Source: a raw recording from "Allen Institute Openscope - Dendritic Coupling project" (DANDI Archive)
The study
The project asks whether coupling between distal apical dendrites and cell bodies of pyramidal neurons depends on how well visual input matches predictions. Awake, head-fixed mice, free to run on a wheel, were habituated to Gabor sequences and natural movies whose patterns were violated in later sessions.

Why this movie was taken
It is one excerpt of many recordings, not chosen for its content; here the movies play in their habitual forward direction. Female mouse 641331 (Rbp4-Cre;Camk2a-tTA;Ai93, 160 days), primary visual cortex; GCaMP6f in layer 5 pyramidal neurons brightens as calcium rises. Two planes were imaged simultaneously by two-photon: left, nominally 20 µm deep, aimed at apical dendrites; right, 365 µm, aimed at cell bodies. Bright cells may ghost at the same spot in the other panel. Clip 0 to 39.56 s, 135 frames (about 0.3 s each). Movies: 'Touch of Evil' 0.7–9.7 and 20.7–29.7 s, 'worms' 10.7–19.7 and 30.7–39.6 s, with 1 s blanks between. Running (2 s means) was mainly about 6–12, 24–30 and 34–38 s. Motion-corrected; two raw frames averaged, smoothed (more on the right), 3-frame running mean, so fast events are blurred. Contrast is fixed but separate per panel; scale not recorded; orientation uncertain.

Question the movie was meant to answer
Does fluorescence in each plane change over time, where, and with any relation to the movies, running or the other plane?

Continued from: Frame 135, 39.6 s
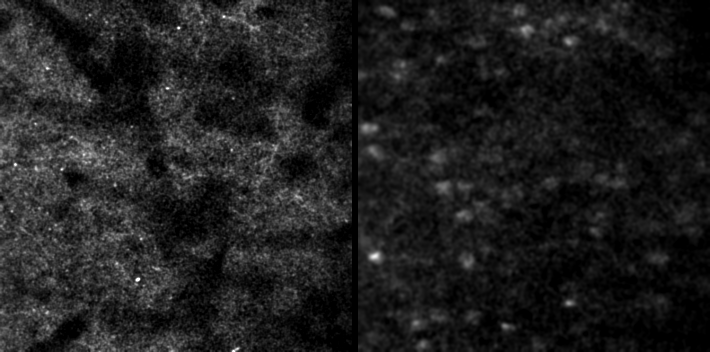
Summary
Layer 5 pyramidal neurons combine input near the cell body with feedback and modulatory input to their superficial tufts. In other work, back-propagating and dendritic calcium spikes link the two compartments. Here, GCaMP6f reports mostly sparse somatic firing in changing sets of neurons: individual somata brighten abruptly and usually dim within one to three seconds, as expected for spike bursts followed by calcium clearance. At least five somata fired together around 18.9 s and were quiet by 20.1 s. Others burst strongly near 27.2 s, 30.4–31.3 s, 31.6–34.8 s and 36.6 s.

The tufts were mostly a dim meshwork, interrupted by isolated branch events at 7.7–8.3 s and 13.0 s. Two wider activations came close to running onsets: one at about 24–25 s, covering about 3% of the plane and largely gone by 26.0 s, and a smaller one at 35.1–35.7 s, covering about 0.6%, followed by a few branches at 36.9 s. The deep plane also had its widest recruitment at 24.2–25.4 s. By 39.6 s, both planes had returned to weak, scattered activity, with one upper tuft process still brightening.

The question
Fluorescence clearly changes in both planes: compare the somata at 0.0, 18.9 and 31.3 s, and the tufts at 18.9 and 24.8 s. Somatic changes are mostly confined to individual cells, whereas the largest tuft changes span the plane.

There is a relation to the films. The 20 s film cycle played twice, and in both planes each location's time course resembled itself most at a shift of 20 s, the tufts even with the first two running bouts left out. Clear examples are somata at 13.3–13.6 and 33.4–33.7 s, a soma at 10.9 and 31.0 s, and a tuft branch at 15.9 and 36.0 s. The effect is modest (mean correlation about 0.15–0.2) and many strong events did not repeat. Another film session from this mouse, in area AM, showed the same 20 s peak; its Gabor session did not. In other V1 work, responses to repeated movies are sparse episodes, precise in time but variable in gain across weeks (PMC8397750).

The relation to running is suggestive: wide tuft events accompanied the second and third bouts but not the first, and both came at film moments when a few tuft segments had lit in the first pass. The planes often rise together, as at 13.0 s and 24.2–24.8 s. Bright somata leave a ghost in the tuft plane at roughly a fifth of their displayed strength, and parents were not traced, so coupling in single neurons stays unresolved.

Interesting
1. Wide tuft activity faded while running continued (24.8–26.0 s; 35.7–36.0 s). Arousal at movement onset may briefly excite tufts before inhibition or adaptation limits them. Confidence is moderate for the timing, low for the mechanism. Many bouts at varied film moments, with pupil and z-drift tracking and silenced cholinergic or noradrenergic input, would test this. Aberrant synchrony is less likely: it was not seen in this genotype unless Cre recombination had occurred in the germline (PMC5604087), and EEG could exclude it.

2. At 18.9 s a somatic group fired without a long tuft branch lighting, whereas at 24.2–25.4 s many branches lit along with many, mostly faint, somata. The planes may sample different neurons, or spike propagation into tufts may vary. Earlier work in V1 found somato-dendritic coupling high and unchanged by locomotion or visual stimulation (PMC6974354), which favours sampling. Confidence is high for the contrast, low for decoupling. Sparse labelling with traced trunks would test it.

3. One soma stayed bright throughout, without a clear transient. It may fire tonically, express more indicator or have raised resting calcium from poor health. Confidence is high for persistence, low for cause. Targeted electrophysiology and a calcium-independent reference fluorophore would separate these.

